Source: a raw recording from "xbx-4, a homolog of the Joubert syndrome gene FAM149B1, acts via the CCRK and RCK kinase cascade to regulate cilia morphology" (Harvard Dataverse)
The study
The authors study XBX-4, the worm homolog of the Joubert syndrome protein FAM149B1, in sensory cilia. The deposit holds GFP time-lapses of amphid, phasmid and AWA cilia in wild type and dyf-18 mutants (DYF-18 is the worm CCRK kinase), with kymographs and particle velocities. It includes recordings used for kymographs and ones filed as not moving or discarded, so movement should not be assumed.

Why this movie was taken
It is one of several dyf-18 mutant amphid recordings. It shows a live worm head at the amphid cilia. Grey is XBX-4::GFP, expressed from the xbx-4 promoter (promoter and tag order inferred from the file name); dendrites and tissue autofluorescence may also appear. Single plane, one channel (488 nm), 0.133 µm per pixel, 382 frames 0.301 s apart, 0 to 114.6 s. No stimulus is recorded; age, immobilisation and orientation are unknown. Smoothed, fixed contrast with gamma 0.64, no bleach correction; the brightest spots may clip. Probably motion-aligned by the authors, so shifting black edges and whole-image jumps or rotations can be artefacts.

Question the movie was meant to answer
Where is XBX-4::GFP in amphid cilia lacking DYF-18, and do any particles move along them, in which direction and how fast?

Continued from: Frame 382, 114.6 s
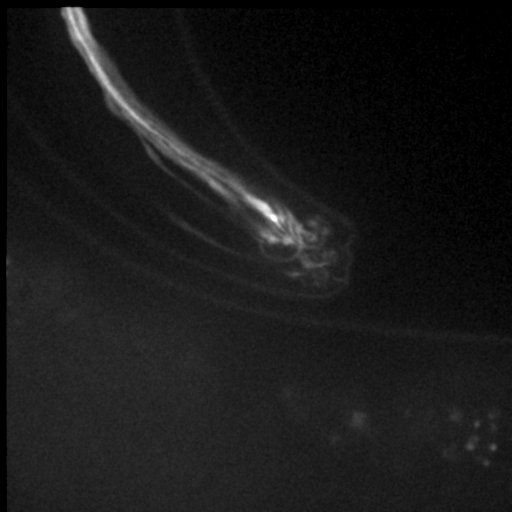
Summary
Amphid neurons send dendrites to the nose, where their cilia sample the environment. In wild-type worms, kinesins and dynein carry IFT trains along these cilia, and DYF-18 helps restrain cilium length; its loss elongates cilia [PMC9391949]. In this dyf-18 mutant, XBX-4::GFP fills the dendrites and is strongest in two clusters at their endings, probably ciliary bases and proximal cilia, with weaker signal in finer processes beyond.

The pool keeps this broad pattern from 0 to 114.6 s, apart from gradual bleaching, so XBX-4 is probably retained or exchanged in balance. The worm moves repeatedly. Possible labial cilia dwindle and recover (about 12–19.6 s, 30–36 s and 61–69 s, and as a compact hook at 80–90 s), with recoveries too fast for regrowth. Head flexes near 24, 99 and 111 s carry the dendrites about 0.4–0.8 µm relative to the endings, moving the streaks as one. Between 68.6 and 69.5 s the focal plane apparently shifts. The lower cluster dims, while the upper one brightens and a loop and an inner line sharpen, and this altered view largely lasts to the end. Several structures changing together suggests focus, though some local loss of XBX-4 cannot be excluded.

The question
The movie answers this partly. It shows where XBX-4::GFP is without DYF-18: along the dendrites, concentrated near their endings, and probably within cilia (0.0, 55.0, 114.6 s). The thin processes beyond the upper cluster are best separated from 69.2 s on, but no marker confirms the base or axoneme. Two wild-type recordings from the same deposit also show filled dendrites with the strongest signal near their endings, so this broad pattern alone need not come from losing DYF-18.

No transport was detected. Kymographs along the strand, inner line, bundle and two cilia-like processes show stationary bands. Trains adding about 10% to the local signal every few seconds at 0.6–0.8 µm per second should have been detected, so frequent bright trains are unlikely. Weaker or rarer trains, or trains in overlapping cilia, could still be hidden, so no direction or speed can be given. Sparser labelling of single cilia, in mutant and wild type, would test this better.

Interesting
The loop beside the lower cluster, faint at first and clear from 69.2 s, keeps its size to the end. It could be the edge of a wing-like cilium, perhaps AWA or AWC, a misshapen mutant cilium, or tissue around the mouth. I am unsure; z-stacks with cell-specific membrane markers in mutant and wild type would decide.

Short processes near the lips carry signal apart from the amphid endings, and similar ones appear in wild type. They may be labial cilia, suggesting that XBX-4 acts in other sensory organs. Confidence is moderate that they are neuronal and low on identity; co-labelling with labial-neuron and axoneme markers would test it.

The separate strand has a broader stretch just past its branch point, seen at 0.0 and 55.0 s and less crisply later. It keeps its place on the strand even when the head flexes, so it is probably a dendritic swelling or overlap rather than moving cargo (moderate confidence). A membrane marker would show its shape, and photobleaching it would show whether XBX-4 there is mobile or anchored.

